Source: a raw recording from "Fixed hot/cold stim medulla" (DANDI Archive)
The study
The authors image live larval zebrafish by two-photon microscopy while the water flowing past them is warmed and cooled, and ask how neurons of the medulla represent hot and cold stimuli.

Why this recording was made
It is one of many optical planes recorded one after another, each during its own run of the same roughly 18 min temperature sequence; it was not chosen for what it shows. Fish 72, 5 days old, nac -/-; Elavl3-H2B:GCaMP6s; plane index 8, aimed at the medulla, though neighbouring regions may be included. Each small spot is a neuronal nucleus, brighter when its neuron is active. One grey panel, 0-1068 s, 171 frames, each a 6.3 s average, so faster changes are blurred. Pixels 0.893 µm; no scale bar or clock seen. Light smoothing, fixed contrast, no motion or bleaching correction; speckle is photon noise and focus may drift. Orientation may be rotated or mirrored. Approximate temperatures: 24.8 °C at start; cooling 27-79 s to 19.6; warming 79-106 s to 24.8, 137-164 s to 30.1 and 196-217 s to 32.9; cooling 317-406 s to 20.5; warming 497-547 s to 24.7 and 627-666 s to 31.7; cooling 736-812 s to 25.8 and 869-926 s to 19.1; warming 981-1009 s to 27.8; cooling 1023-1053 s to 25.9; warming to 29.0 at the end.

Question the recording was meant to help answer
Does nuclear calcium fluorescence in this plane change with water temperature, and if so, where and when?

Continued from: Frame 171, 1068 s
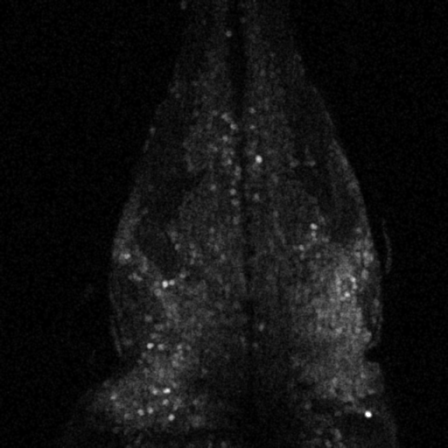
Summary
Hindbrain neurons in this plane turn falling temperature into a large, adapting signal. Trigeminal afferents are the likely input, but are not identified here. The strong lateral rostral cluster starts first in the larger coolings (from about 345 and 873 s) and responds partly while the water is still warm (333-364, 766-804 s). A broader bilateral population, including paramedian columns and rostral lobes, follows with a lag of only about 5-25 s and reaches half strength mostly near 21-23 °C in all three deep coolings. In cold holds, while the water drifts slightly colder or stays near 19 °C, these neurons fade, the cluster's core keeps half or more of its signal, and the caudal columns hold or grow (427-503, 942-974 s). Rewarming ends most activity within a few frames (79-101, 503-515, 974-993 s).

Warming brings brief bilateral bursts, at 107, 214, 528, 660 and 999 s. The paramedian tissue brightens by about 40-130% in one frame, and the nuclei then fade in place over two or three frames, so these are probably real firing, with brain movement added. A similar burst at 785 s came during cooling. The 144 and 1068 s frames share one set of outlines, while 0, 396 and 905 s share another, so the imaged plane partly follows temperature history.

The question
Yes for cooling, partly for warming. Nuclear calcium fluorescence rises with cooling, most strongly in the lateral rostral cluster, then in paramedian, opposite lateral and rostral-lobe neurons. The best evidence is 333-408 s and 873-930 s, supported by 37-75 s, although the first rise in the cluster began before cooling. The 0, 396 and 905 s frames show similar anatomy, yet far more nuclei are bright during cooling, so plane change alone cannot explain it. Other planes of this fish and a recording from another fish show the same three cold waves. Fading during holds suggests sensitivity to falling temperature, while the repeated 21-23 °C half-point and the sustained core and caudal signal suggest a part set by cold itself.

Bursts accompany five of the six completed warmings, and two other planes of this fish burst at about the same moments at 214 and 528 s, one of them also at 660 s. Whether they encode warming or a swim it triggers is open, because swimming was not measured. Neurons that signal sustained warmth are not established: most candidates fade on the plateau or change with the plane. Temperature-dependent GCaMP kinetics could alter amplitudes.

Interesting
1. The cold-responsive cluster is much stronger on one side, at 396 and 905 s. Tilt is the likeliest reason: neighbouring planes of this fish cut the two halves unequally and share the bias, while another fish responds more evenly. Confidence in a functional asymmetry is low. Volumetric imaging in several fish, with a calcium-independent nuclear marker, would test it.

2. The warming bursts fall into two repeating patterns. Those at 107, 528 and 999 s, near 22-25 °C, resemble each other, and those at 214 and 660 s, near 31-32 °C, resemble each other and emphasise the strings bordering the neuropil. Different motor programmes at different temperatures are possible, but the plane also differs with temperature. Confidence is moderate that they are real activity, low on meaning. Tail recording with motion-corrected volumes would decide.

3. Far caudal columns toward the spinal cord build up late in both cold holds, when most other neurons fade, but appear early in the fall from hot water (320-352 s). They could integrate cold or carry descending drive; a moving plane could explain the early appearance. Confidence is moderate for the late build-up. Long holds at several cold levels would test it.

